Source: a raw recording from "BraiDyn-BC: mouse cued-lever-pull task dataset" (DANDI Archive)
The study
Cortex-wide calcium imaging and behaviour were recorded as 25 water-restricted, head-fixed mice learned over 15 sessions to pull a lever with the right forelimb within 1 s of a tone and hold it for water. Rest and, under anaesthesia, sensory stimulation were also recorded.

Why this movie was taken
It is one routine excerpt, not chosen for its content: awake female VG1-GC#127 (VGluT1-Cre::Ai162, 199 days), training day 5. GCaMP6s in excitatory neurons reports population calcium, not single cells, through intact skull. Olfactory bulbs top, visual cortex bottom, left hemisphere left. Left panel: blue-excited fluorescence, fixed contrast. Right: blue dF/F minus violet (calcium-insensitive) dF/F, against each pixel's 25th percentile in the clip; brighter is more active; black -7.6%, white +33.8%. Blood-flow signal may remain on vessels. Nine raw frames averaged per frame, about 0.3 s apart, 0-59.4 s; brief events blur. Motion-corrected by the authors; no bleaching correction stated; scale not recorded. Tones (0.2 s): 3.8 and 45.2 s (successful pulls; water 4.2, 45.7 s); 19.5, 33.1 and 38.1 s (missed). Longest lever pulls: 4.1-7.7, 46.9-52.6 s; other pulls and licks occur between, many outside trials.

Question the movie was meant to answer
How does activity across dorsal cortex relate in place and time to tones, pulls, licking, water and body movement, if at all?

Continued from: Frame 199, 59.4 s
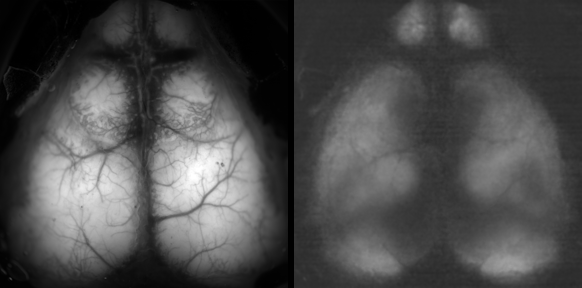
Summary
GCaMP6s pools calcium from many excitatory neurons, whose thalamic, long-range cortical and callosal connections probably help distant areas change together. Two patterns alternated, mostly in both hemispheres. In the slower one, limb and trunk somatosensory cortex, often with anterolateral cortex at the start, stayed active for seconds while medial frontal cortex was low. It accompanied bouts of licking, pulling and body movement (4.5-10.5, 13.5-17, 20.4-21.9, 46.8-56.7 and 57.9-59.4 s), cued or not.

In the faster one, much of dorsal cortex rose within about 0.3-0.6 s and quieted within about a second, near 18.3, 24.3, 27.9, 29.4, 33.6, 37.8, 40.5 and 45.6 s, always while body movement was below its session average. The layout varied: limb and trunk cortex was weak at 29.4 and 40.5 s but strong at 27.9 and 33.6 s. Deep pauses followed some bursts, and single regions could act almost alone: lateral and medial frontal (22.2 s), visual (23.4 s) and anterolateral frontal cortex (30.3 and 37.2 s). Such shifts may reflect arousal, whisking or movement preparation.

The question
Partly answered. Body movement has the clearest cortical relation: limb and trunk signal averaged about 13% in 2 s periods of above-average movement and 3% otherwise (correlation about 0.8), while medial frontal and right whisker cortex showed none. Similar central patches follow movement in a rest recording and another task session of this mouse and in a second mouse. Pulls and licks overlap too much to separate their cortical effects, and the two hemispheres moved together without a consistent left bias.

Anterolateral cortex rose 0.3-0.4 s after the first lick in both rewarded trials, but 0.3 and 1.1 s after water, so licking or its accompanying movement times it better than reward. Tones had no consistent response: one success gave a modest lift, the other a surge at 45.6 s, and the missed tones met a trough, a medial rise already under way and a falling burst. Many more trials and whisker and pupil records are needed.

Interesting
1. The sinus and its veins brightened with licking. All but two of the 65 frames with clear brightening contained lick contacts, and the others came within 0.3 s of one, whereas pulls without licks (29.2-29.4 and 45.7 s) gave none and licks without pulls (20.1, 31.2, 38.4 s) did. The same link recurs in another session of this mouse, more weakly in a second mouse. Licking or bracing may shift the brain or change venous pressure. Confidence is high for the association and low for the mechanism; motion tracking, GFP-control mice and vessel-diameter imaging could test it.

2. Several bursts came shortly before licking or pulling (24.3, 33.6, 37.8, 40.5, 45.6 s), but others did not (18.3, 27.9 s). They could be preparation, or a spontaneous state from which movement sometimes starts. The excess here is not clearly above chance, so confidence is low; aligning many bursts to lick and lever onsets would decide it.

3. The olfactory bulbs were low at six of the eight widespread bursts, but not at 18.3 or 29.4 s, and were brighter during movement. Sniffing or arousal could shift bulbs and cortex differently. Confidence is moderate for the pattern and low for the cause; respiration and pupil recordings could test it.

